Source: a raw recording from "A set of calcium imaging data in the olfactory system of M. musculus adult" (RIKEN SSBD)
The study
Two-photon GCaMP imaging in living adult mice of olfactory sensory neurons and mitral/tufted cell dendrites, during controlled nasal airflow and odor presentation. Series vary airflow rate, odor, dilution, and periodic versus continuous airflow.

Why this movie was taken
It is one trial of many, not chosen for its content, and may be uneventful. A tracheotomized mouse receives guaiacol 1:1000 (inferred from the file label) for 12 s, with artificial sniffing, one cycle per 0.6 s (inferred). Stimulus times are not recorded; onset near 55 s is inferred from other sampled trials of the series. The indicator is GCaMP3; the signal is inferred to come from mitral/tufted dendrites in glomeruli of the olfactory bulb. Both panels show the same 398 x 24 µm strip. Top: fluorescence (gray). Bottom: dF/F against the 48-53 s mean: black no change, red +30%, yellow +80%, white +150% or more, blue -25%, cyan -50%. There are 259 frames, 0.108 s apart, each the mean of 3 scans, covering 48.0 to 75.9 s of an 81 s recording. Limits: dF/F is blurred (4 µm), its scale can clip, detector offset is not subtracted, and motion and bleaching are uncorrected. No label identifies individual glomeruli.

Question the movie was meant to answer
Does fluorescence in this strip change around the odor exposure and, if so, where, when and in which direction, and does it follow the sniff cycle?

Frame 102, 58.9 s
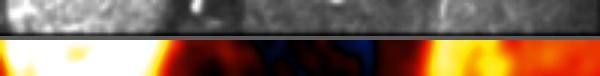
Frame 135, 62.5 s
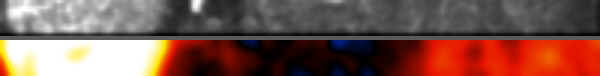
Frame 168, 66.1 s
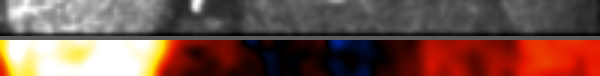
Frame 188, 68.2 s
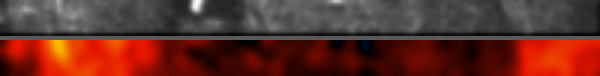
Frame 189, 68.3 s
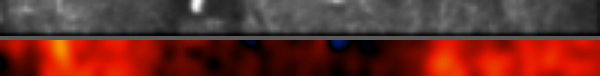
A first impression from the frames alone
Two glomerular territories with similarly fast onsets diverge almost completely during one odor exposure. Seen: both largely exceed 150% by 55.2 s. The narrow territory then descends in sniff-spaced steps with a time constant near 3 s to about 20% by 66.1 s, while the broad one loses only about a fifth of its mean raw response and keeps refilling. Known: adaptation and presynaptic inhibition can differ among glomeruli. Inference: the fade is local, and the relative activity pattern for guaiacol changes during exposure. Clipping and possible indicator saturation make the exact contrast uncertain.

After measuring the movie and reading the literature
One odor, two glomeruli: one fades, then returns
In one recording of a mouse smelling one odor for about 12 seconds, two odor-processing spots switched on together; one stayed on, while the other faded almost to nothing and came back, pulsing with each artificial sniff, about 1.5 seconds after the strong response in the first spot ended.

The decisive tests of cause are missing: no repeat trial, dilution series, axon imaging, drug or measured odor was available. What follows is one trial, in which 1 of 3 odor-responsive territories fades and returns.

Guaiacol switches on two territories in the same 0.1-s frame, and for about a second they are equally bright. The broad one stays lit, pulsing with each 0.60-s artificial sniff by an unchanged amount, and loses about a fifth of its dF/F, only about 11% of its raw brightness. The narrow one holds a nearly unmodulated plateau for about 1.5 s, then steps down from 2.55 to 0.26 dF/F. A delayed sigmoid fits better than the 3.7-s exponential. All 4 tiles of the narrow territory keep only 9-12% of their peak; all 6 broad tiles keep 74-87%. Drift, bleaching, clipping, offset and frame averaging do not explain this. The observation is confirmed.

The interpretation is partly supported. The fade is local, but the same trace then shows something the finding omits. About 1.5 s after the broad territory's last full peak, the narrow one jumps up at 68.3 s and answers 11 of 11 analysed sniffs. At matched brightness its sniff steps are 8.8 units in the fade and 14.4 after the return, so the loss is not only indicator compression.

My reading, about 50%, is that strong odor silences this glomerulus and weaker drive reactivates it, in the sensory neurons or through bulbar inhibition; the movie cannot separate these. Several measurements go against parts of it. Sniff amplitudes do not decline over 7 s after the odor, as a washing-out residue should make them, so a constant leak, or a rebound on airflow-driven input, is needed. Narrow and broad fall together in time (0.94), which fits one shared process of unequal strength. The right neighbour is uncorrelated with the fade (-0.11). The unmodulated plateau may be a ceiling in the narrow territory's indicator. Sensitivity, residue and mechanism are untested.

The source paper could not be found or opened; the file name suggests the series belongs to a Figure 5 or S5. The nearest opened paper is PMC11908152: sensitive mitral/tufted glomeruli often respond less at high concentration, but as a stable smaller response, not a collapse. Heterogeneous output adaptation (PMC8474650) and rare OFF glomeruli (PMC3578271) are also known. Lecoq et al. 2009 could not be read. Unequal fading is a known kind of event; the fade followed by a sniff-locked return in one glomerulus is what remains to test.

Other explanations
1. Lasting local adaptation or presynaptic inhibition alone (the first reader's wording), about 20%. For: smooth fade over seconds; narrow and broad means fall together in time (correlation 0.94), so a shared process of unequal strength is possible. Against: it needs added recovery and continuing drive to explain the return. Not tested further.
2. Post-odor rebound or unmasked airflow-driven activity without residual odor, about 20% (raised from 10%). For: it begins after offset, and sniff amplitude does not decline over 7 s; narrow had weak sniff modulation before odor (1.1 units). Against: the later modulation is 13 times larger; broad, nearly unmodulated before odor, now is modulated; the right territory, which had clear pre-odor sniff modulation (2.45), has only 0.4-1.0 afterwards.
3. Indicator saturation distorts the contrast, about 7%. For: narrow's plateau has only 1.7±0.5 units of modulation against 15.9±1.1 in broad at equal brightness, which could be a ceiling in narrow alone. Against for the fade itself: broad's transients are unchanged throughout and it collapses promptly (tau 0.56 s).
4. Motion, focus, bleaching, clipping or splice, under 3%.
5. Mutual inhibition with the right neighbour is a version of the main explanation: during recovery they are anticorrelated (-0.94), but two slow trends would give this, and during the fade they are uncorrelated (-0.11). That counts against the right neighbour causing the fade.

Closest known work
NEAREST OPENED: PMC11908152, Subramanian, Storace et al. 2025 preprint. Same: 2-photon mitral/tufted glomeruli; 39% of 915 categorized glomeruli rise then fall with concentration and these are more sensitive; modelled by saturating input plus interglomerular inhibition. Differs: compared across concentrations; the paper says the drop 'is not a rapid adaptation to the stimulus' but a smaller response throughout. LEFT AS NEW: within one exposure, a strongly driven glomerulus collapses over seconds and returns, sniff-locked, after offset. This is one glomerulus in one trial, and novelty is limited to passages I read.
- PMC8474650 (opened): Storace and Cohen 2021. Same: output adapts heterogeneously among glomeruli. Differs: repeated 3-s pulses; no fade and sniff-locked return in the text read.
- PMC3578271 (opened): OFF responses in 3% of juxtaglomerular cells and 2% of 91 responding glomerular regions; inhibited neurons can rebound. Differs: no ON, silent, ON-again glomerulus in passages read.
- PMC9352350 (opened): rare input responses declining before odor offset, presumed sensory neuron adaptation; no return described in passages read.
- PMC6175855 (opened): optogenetic single glomerulus; nothing comparable in passages read.
- PMC6666444 (not openable): Lecoq et al. 2009, 'Peripheral adaptation codes for high odor concentration in glomeruli'; by title possibly the closest precedent, so novelty is uncertain.
Depolarization block of sensitive olfactory neurons in insects is recall only; searches did not return it.

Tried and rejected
- Clipping, drift, repeated frames, bleaching or global change: rejected.
- Offset dependence: ratios unchanged.
- Mixed fading and non-fading pixels in narrow: rejected, 4 of 4 tiles agree.
- Projection and averaging: each frame is a mean of 3 scans, about 5.6 frames per sniff, plus smoothing. This lowers sniff amplitude for all territories alike and hides onset order below 0.1 s; it cannot make one territory fade and return. One optical plane means a depth-restricted change cannot be excluded, but matched morphology and the flat strip make a focus shift unlikely. The dF/F panel clips; I used the gray panel. The excerpt ends at 75.9 s, so how long the return lasts is unknown.
- Residual odor washing out: not supported. My first report used residual odor without this test; confidence is lowered.
- Inhibition by the right neighbour as cause of the fade: not supported (correlation -0.11).
- Shift of narrow's sniff timing: below frame time, not relied on.

